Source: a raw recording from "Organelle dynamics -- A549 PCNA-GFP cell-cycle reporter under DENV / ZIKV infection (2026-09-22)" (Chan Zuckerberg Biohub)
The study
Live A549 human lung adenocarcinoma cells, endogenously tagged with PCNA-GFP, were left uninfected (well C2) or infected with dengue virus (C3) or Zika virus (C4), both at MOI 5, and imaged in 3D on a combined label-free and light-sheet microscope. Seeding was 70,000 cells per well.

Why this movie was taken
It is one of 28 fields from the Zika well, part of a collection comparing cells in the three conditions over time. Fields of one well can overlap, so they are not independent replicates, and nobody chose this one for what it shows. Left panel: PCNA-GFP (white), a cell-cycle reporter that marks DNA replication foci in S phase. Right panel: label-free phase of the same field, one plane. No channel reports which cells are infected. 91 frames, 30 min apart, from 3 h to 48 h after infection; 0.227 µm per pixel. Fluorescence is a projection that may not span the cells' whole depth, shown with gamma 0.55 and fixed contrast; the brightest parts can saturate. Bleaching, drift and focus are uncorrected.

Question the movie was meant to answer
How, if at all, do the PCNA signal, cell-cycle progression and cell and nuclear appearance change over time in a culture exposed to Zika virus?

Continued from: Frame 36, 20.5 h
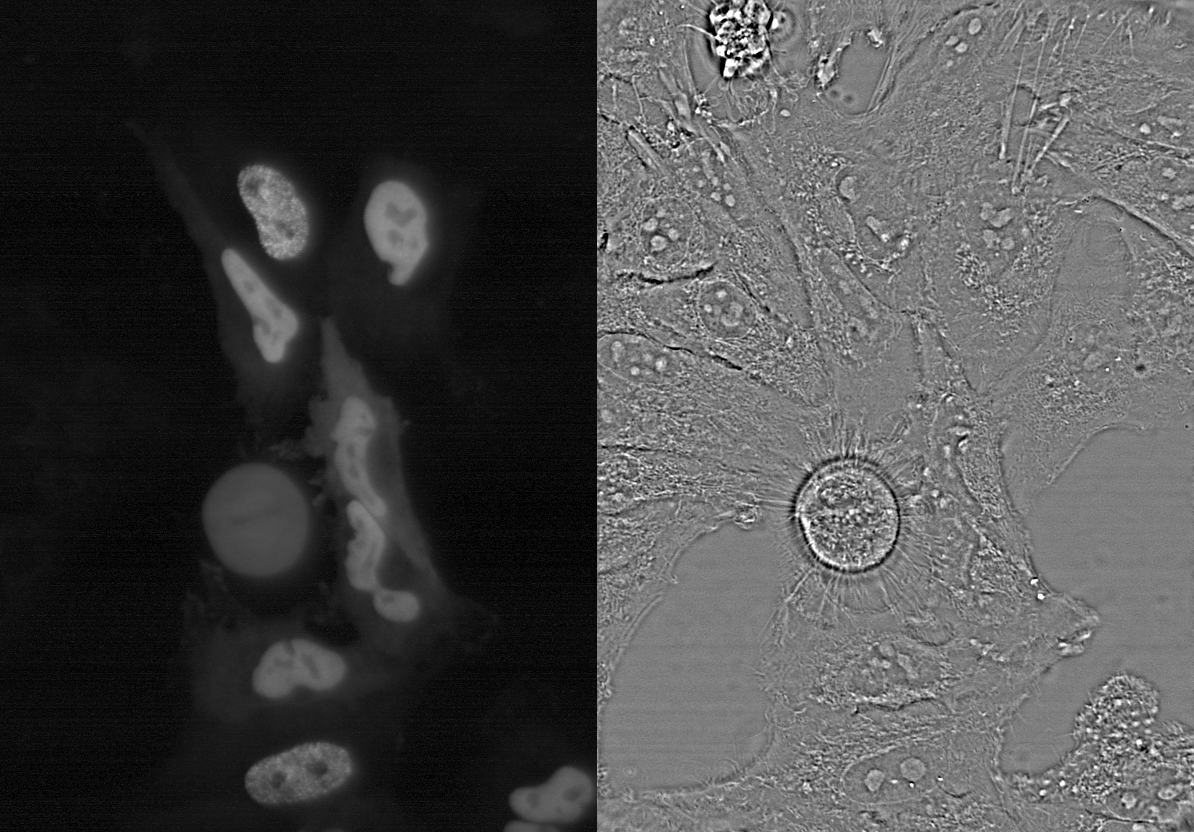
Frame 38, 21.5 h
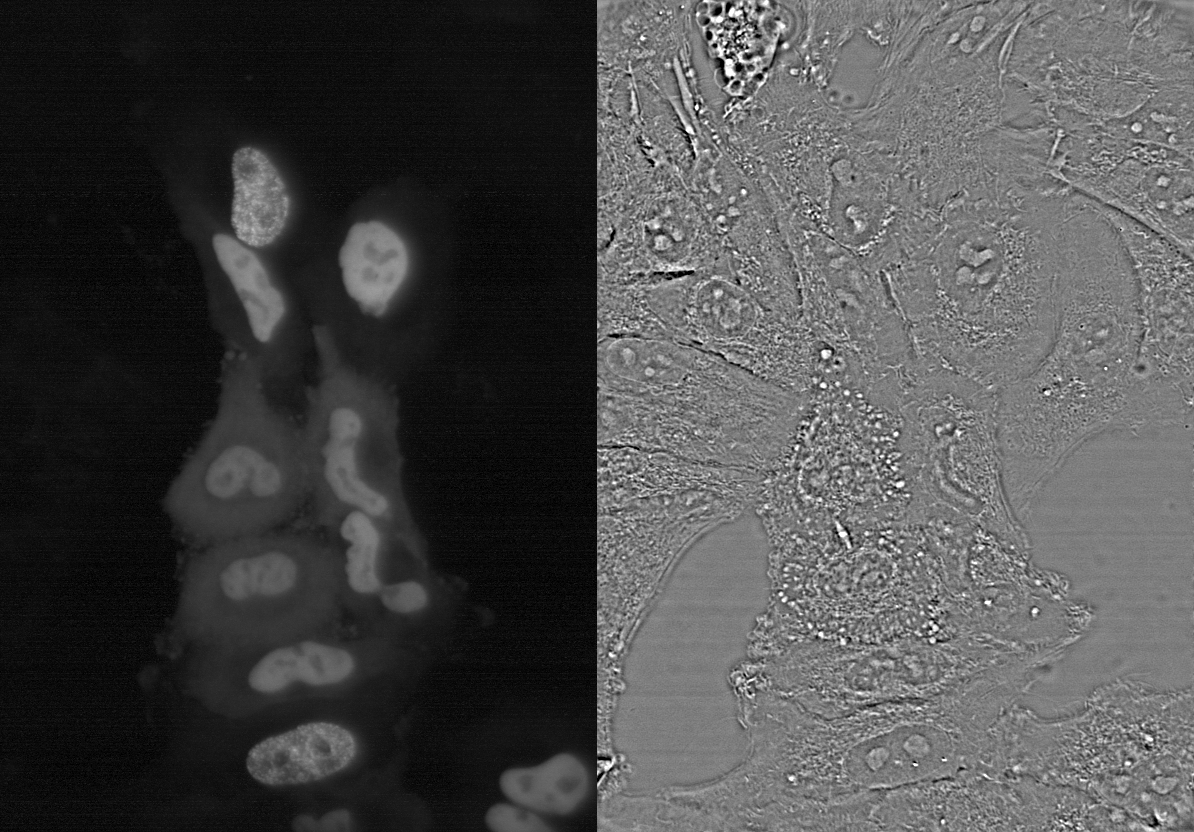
The lobed central cell completes mitosis: by 21.0 h two daughters have already flattened, and both have begun to concentrate PCNA in re-formed nuclei. Their nuclei grow and brighten to about twice the cytoplasmic level by 21.5 h, though much PCNA remains cytoplasmic, so import is probably still under way. A short rod between them in phase may be the midbody. Both nuclei are indented, but neither daughter shows a separate micronucleus, so chromatin from the mother's bleb may have rejoined a main nucleus; the projection could hide a small fragment. The slow S phase thus still led to division.

The upper and lower-edge cells keep fine foci and remain in S. In the elongated daughter of the lowest cell, the neck still joins a curved nuclear body to a smaller terminal lobe, favouring one constricted nucleus. The long nucleus just above it belongs to a different cell, a daughter of the upper central cell born at 14.5 h, which is why a gap separates the two.

The PCNA-GFP-poor cell at the upper edge remains rounded and covered in swollen blebs after 3 h, strengthening the case for death, cause unknown.

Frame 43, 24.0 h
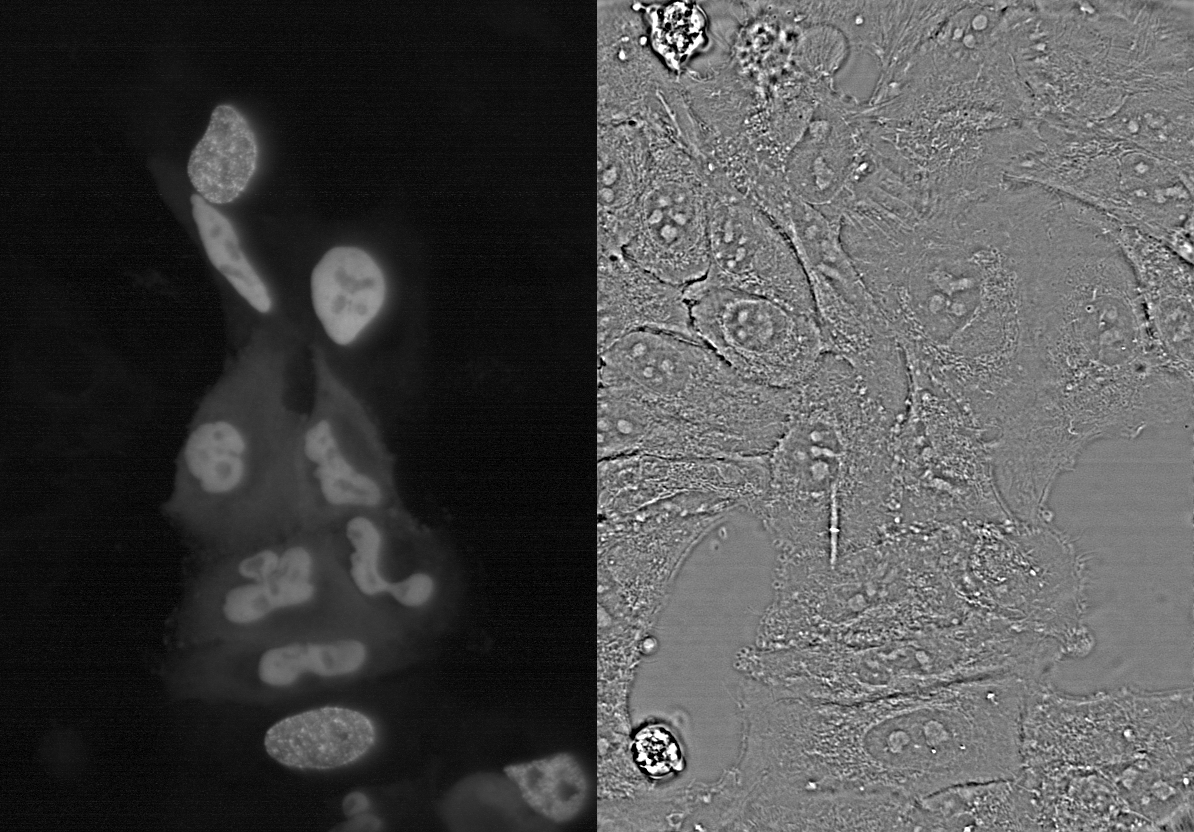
The lobed cell's daughters resume interphase, returning PCNA to their nuclei at an ordinary pace while one nucleus deforms. Nuclear PCNA rises from about 2 to 3.3-3.5 times the cytoplasmic level between 21.5 and 24.0 h. Uninfected daughters in the same study reach about 3 at this age, so the PCNA left in the cytoplasm fits continuing import and needs no leaky envelope. The upper nucleus rounds up while its sister becomes deeply folded. The probable midbody bridge lengthens, so abscission seems incomplete.

At the far lower corner, another PCNA-GFP-expressing cell probably divides. Its PCNA is nuclear at 21.5 h, then spreads through the cell as it draws in its margins at 22.0 h; the cell is round at 22.5-23.0 h and has flattened by 24.0 h, with weak nuclear PCNA returning. Its neighbour enters S phase between 22.0 and 22.5 h as smooth PCNA breaks into foci; the upper and lower-edge cells remain in S.

In the elongated cell, the curved nuclear body borders cytoplasm with little PCNA. Zika replication vesicles are known to cluster on one side of the nucleus in A549 cells by 24 h [PMC13288479], so this could be a replication site, but Golgi, vacuoles or abnormal mitosis could also explain it.

The blebbed cell loses phase contrast beside a clear balloon, fitting membrane failure. Two more refractile rounded bodies appear and persist, probably dying or dead, but Zika's role remains unproven.

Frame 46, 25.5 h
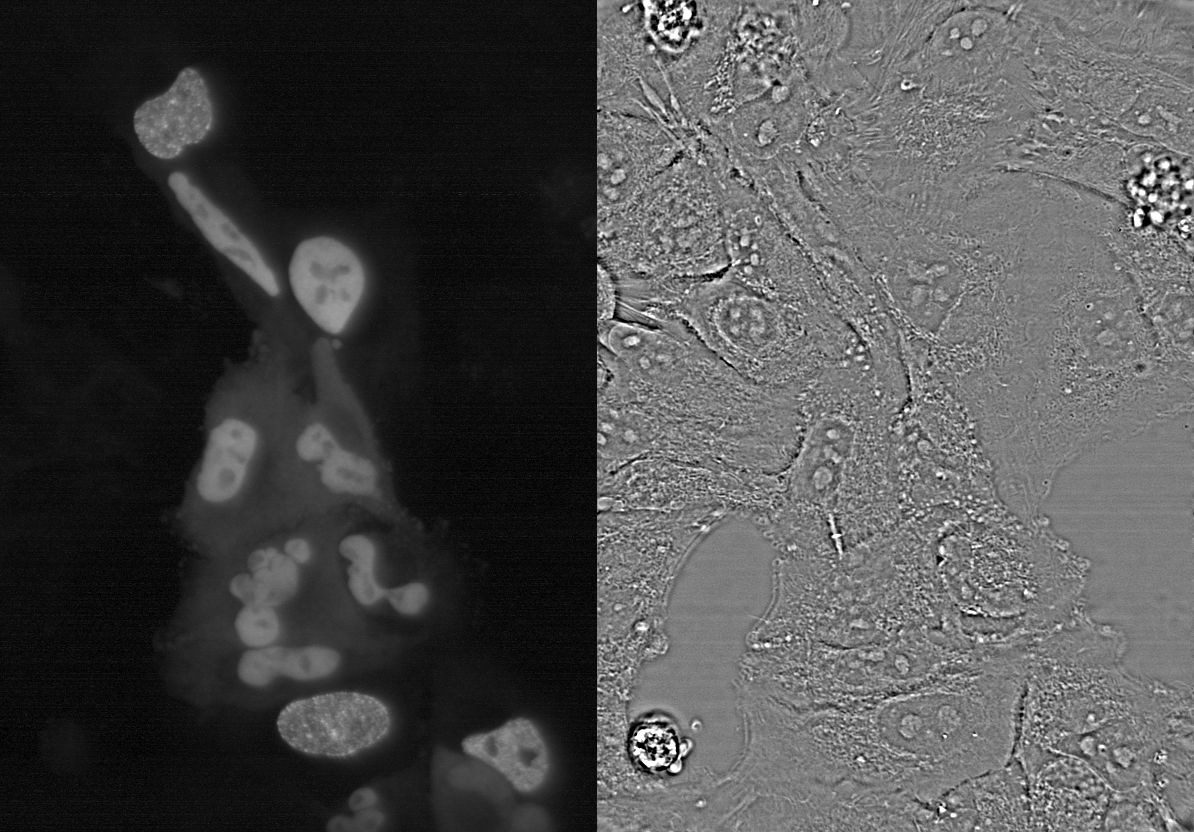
The folded daughter's nucleus breaks up into rounded lobes while its cell stays flat. PCNA outlines a protruding lower lobe by 25.0 h and a cluster of knobs by 25.5 h; the projection cannot show whether they remain connected. Because this worsens hours after mitosis, a segregation error alone explains it poorly. Weak lamina or cytoskeletal force is plausible, and flaviviruses are known to remodel the cytoskeleton around replication sites; early apoptosis is possible, but the cell has not shrunk or rounded. Its sister's nucleus instead elongates smoothly. The probable midbody bridge shortens sharply between 24.5 and 25.0 h, so it may have been cut or retracted.

Beside the elongated cell's curved nuclear body, the cytoplasm forms a better-bordered granular zone, consistent with, but not proof of, a viral replication compartment.

The upper and lower-edge cells remain in S with brighter spots, perhaps nearing mid S. A PCNA-GFP-poor cell at the left margin pulls up on retraction fibres, possibly entering mitosis, while another refractile, blebbed body appears at the opposite margin, probably dying.

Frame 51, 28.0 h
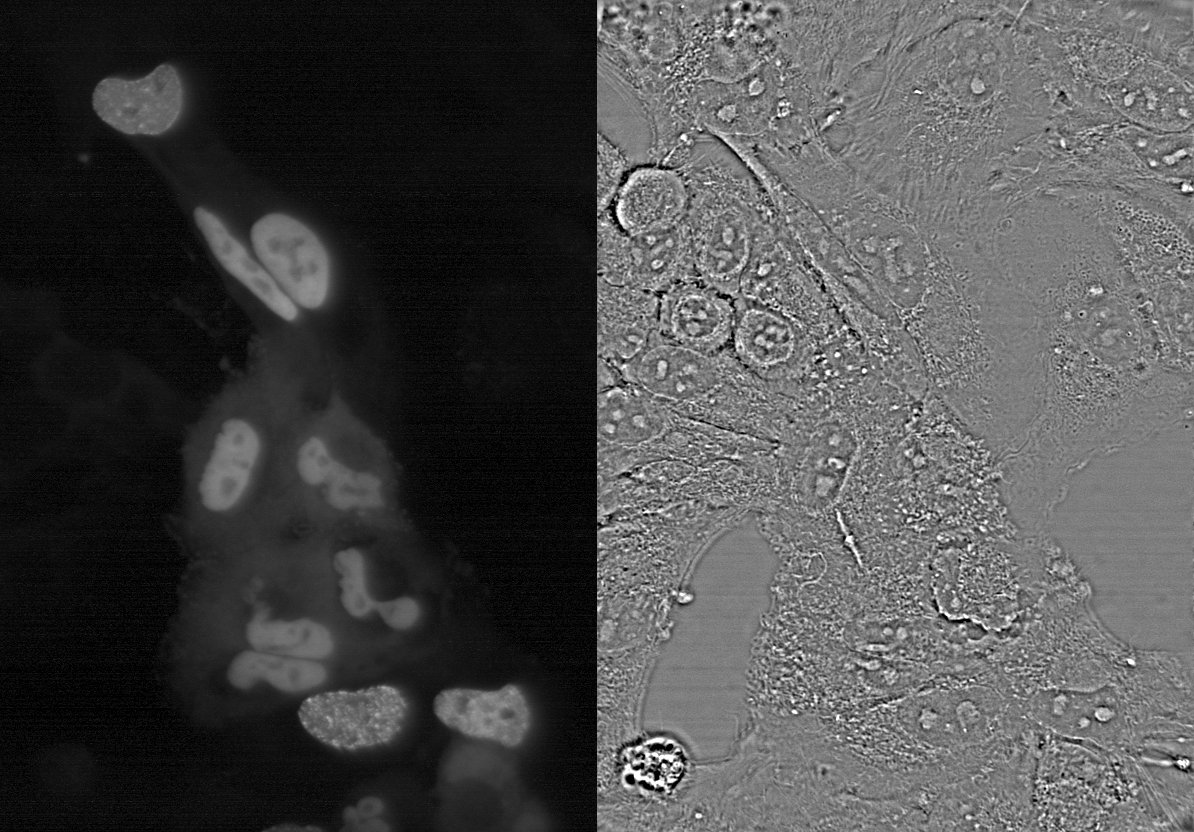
The folded daughter partly restores its nuclear shape. Its knobs merge or withdraw from 26.0 h, and by 28.0 h one smooth curved body lies against a neighbouring nucleus, leaving a faint tail. This reversal argues against apoptotic fragmentation and favours a deformable nucleus squeezed by cytoskeletal forces. The midbody-like rod also persists and lengthens slightly, so my suggestion that it had been cut looks less likely.

In the upper central cell's daughter beside the group, the nucleus now bends sharply around an oval, PCNA-poor patch that has lain next to it since about 18 h. In the elongated cell below, the zone gains a sharper, irregular border in phase. Similar zones in two neighbours of different parentage could be growing viral replication sites, though vacuoles or crowded organelles remain possible.

PCNA-GFP-poor cells on the left keep dividing: one has a probable metaphase plate at 26.0 h and two daughters by 26.5 h, another rounds at 27.0 h and divides by 27.5 h, and another is round at 28.0 h. The upper and lower-edge cells remain in S, yet no tracked PCNA-GFP daughter has begun replicating, 7 to 18 h after its birth; two uninfected daughters entered S about 8 h after mitosis. The smooth pair at the top are not sisters: the slender nucleus belongs to a daughter born at 14.5 h, the broader one to a cell that has shown no replication foci since 3 h.

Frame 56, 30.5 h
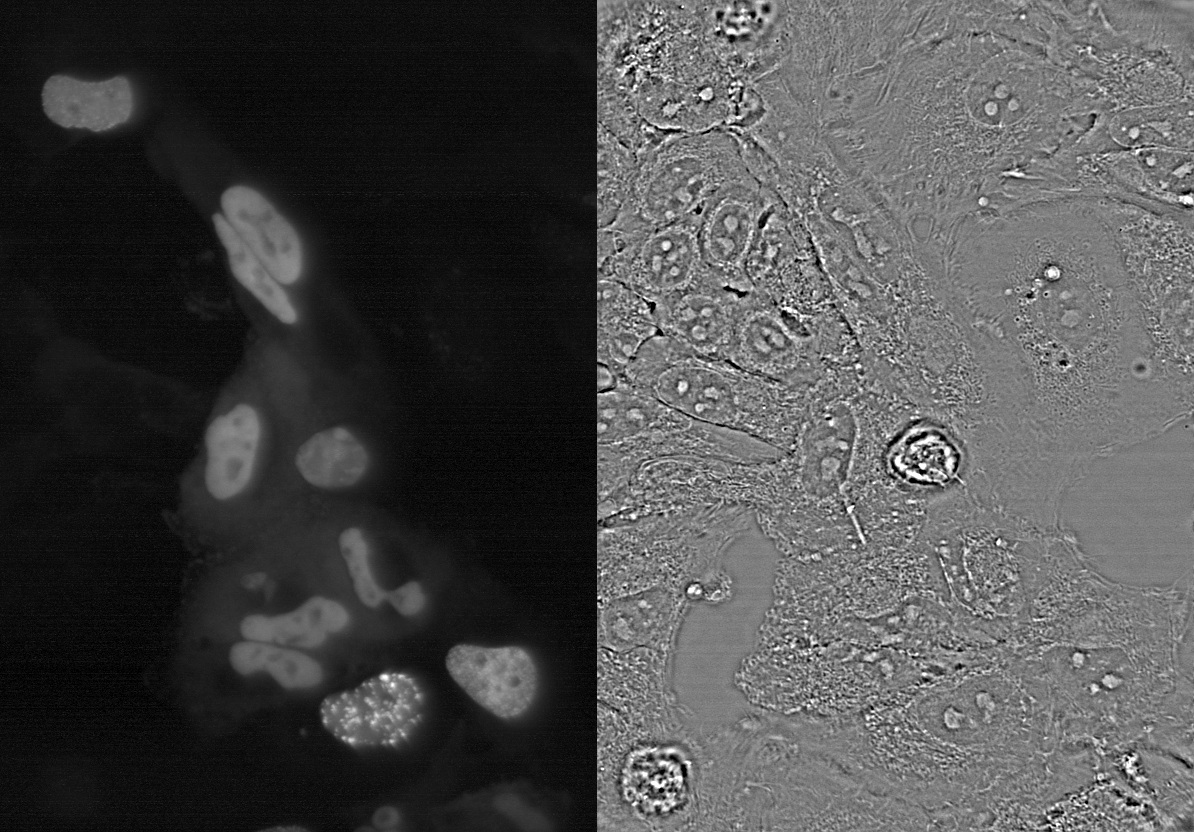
One cell in the central group dies with an apoptosis-like sequence, the first death here in a PCNA-GFP-expressing cell followed from a flat state. It is the upper central cell's daughter, 15 h old, and never entered S phase. It is flat at 29.0 h, its nucleus bent around the PCNA-poor zone. By 29.5 h it has rounded and is covered in blebs, with the nuclear signal broken into clumps. By 30.0 h it has shrunk and PCNA is dimmer and spread through the cell; by 30.5 h it is a smooth, refractile body. Shrinkage without daughters argues against mitosis. The zone preceded death, so viral replication stress is plausible but unproven. The elongated cell below, with its constricted nucleus, stays flat.

The lower-edge cell's PCNA gathers into fewer, brighter foci, marking advance toward late S about 15 h after it began replicating. The upper-edge cell, which entered S at the same time, loses its foci to a mostly smooth signal with a few rim spots, so it is probably finishing S. The rounded PCNA-GFP-poor cell flattens by 28.5 h, apparently as two daughters.

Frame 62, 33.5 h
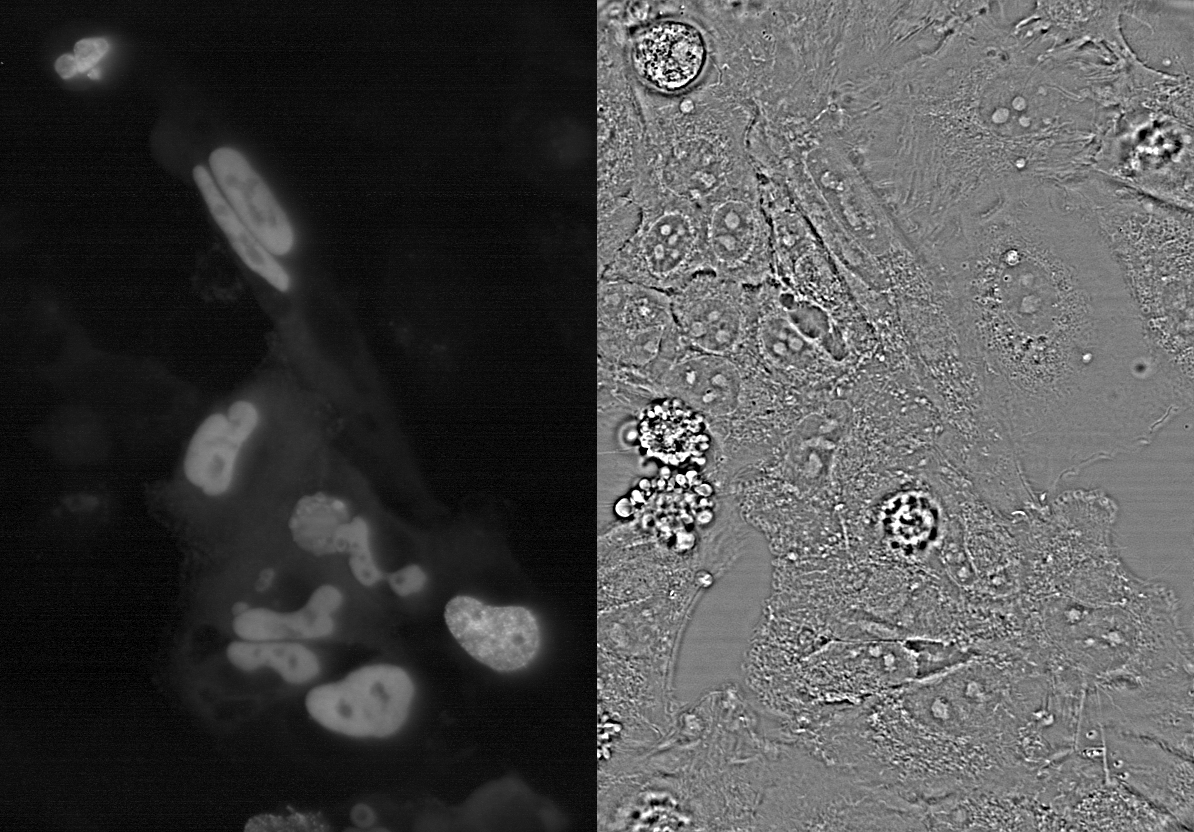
A second PCNA-GFP-expressing cell dies, this time soon after finishing DNA replication. The upper-edge cell's PCNA is smooth at 31.5 h, consistent with G2 after about 15 h of S phase. By 32.0 h its nucleus has shrunk sharply and the cell is heavily blebbed, by 32.5 h the nuclear signal has split into bright clumps, and by 33.5 h the cell is a rounded refractile body. Clumping rather than PCNA dispersal argues for apoptosis-like death over mitosis; a viral cause is plausible but unproven.

The lower-edge cell completes S after about 16 h, longer than the lobed cell's 12 h: its large late-S foci persist at 31.0 h, then almost vanish by 31.5 h as clamps return to the soluble pool. It remains in probable G2 at 33.5 h. Its neighbour keeps granular foci, so it is still replicating.

Two adjacent PCNA-GFP-poor cells at the left are covered in swollen blebs by 33.5 h, probably dying, though blebbing daughters remain possible. The smooth nucleus above the central group becomes notched, while the first dead cell's remnant stays against its neighbour.

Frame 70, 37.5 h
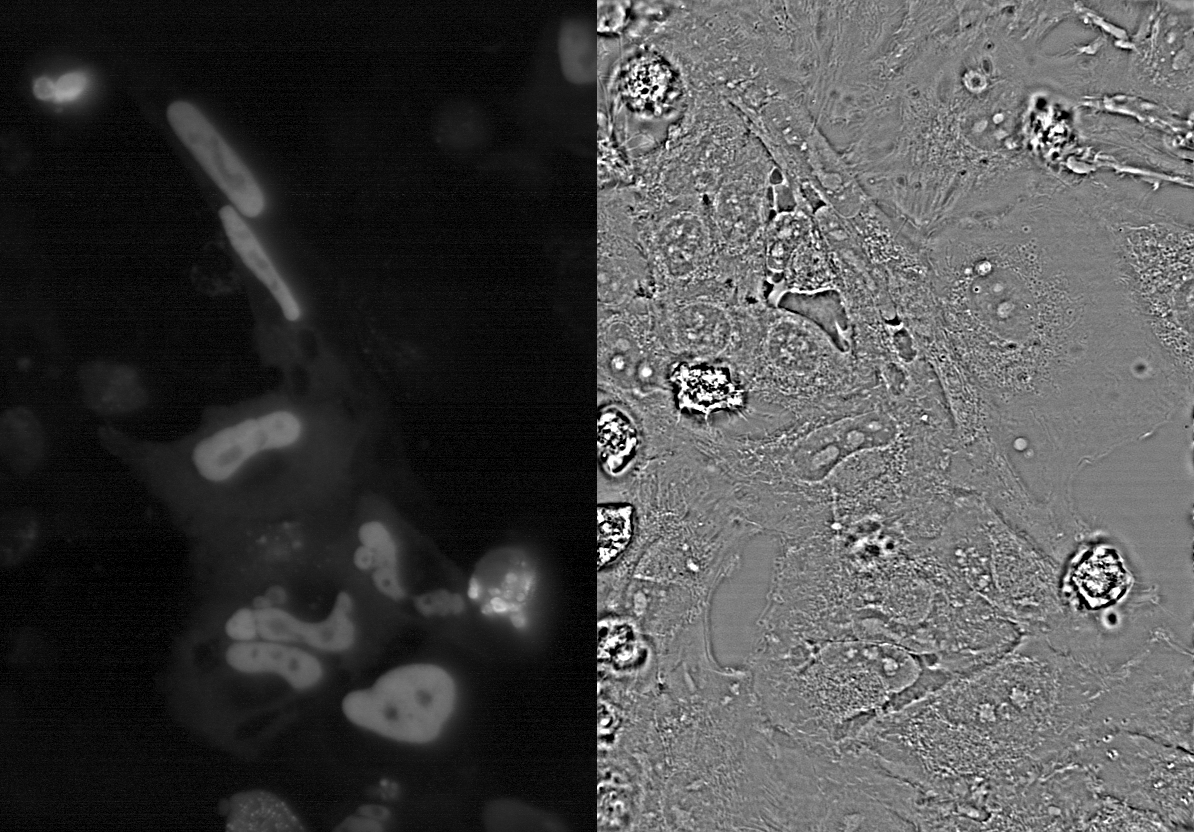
A third PCNA-GFP-expressing cell dies, this time directly from S phase. Its nucleus still holds granular replication foci at 35.5 h; by 36.0 h the cell has retracted and blebbed, its PCNA compacted into bright clumps, and by 37.0 h it is a rounded body with vesicle-like fragments. The brightness reflects condensation of nuclear contents, not more replication. The abrupt collapse fits apoptosis-like death; replication stress or infection could contribute.

The first dead cell's remnant loses its refractile outline after about 35 h, leaving small PCNA spots, either by secondary lysis or engulfment by a neighbour.

The lower-edge cell remains in probable G2 about 6 h after S, against 2-3.5 h in earlier cells. It pulls in its margins at 35.5-36.0 h but respreads with its nucleus intact, so it did not enter mitosis; a G2 checkpoint delay is plausible.

Another PCNA-GFP-poor cell at the left rounds and blebs by 37.0 h, probably dying. Yet a bottom-edge nucleus retains foci, so replication has not stopped everywhere.

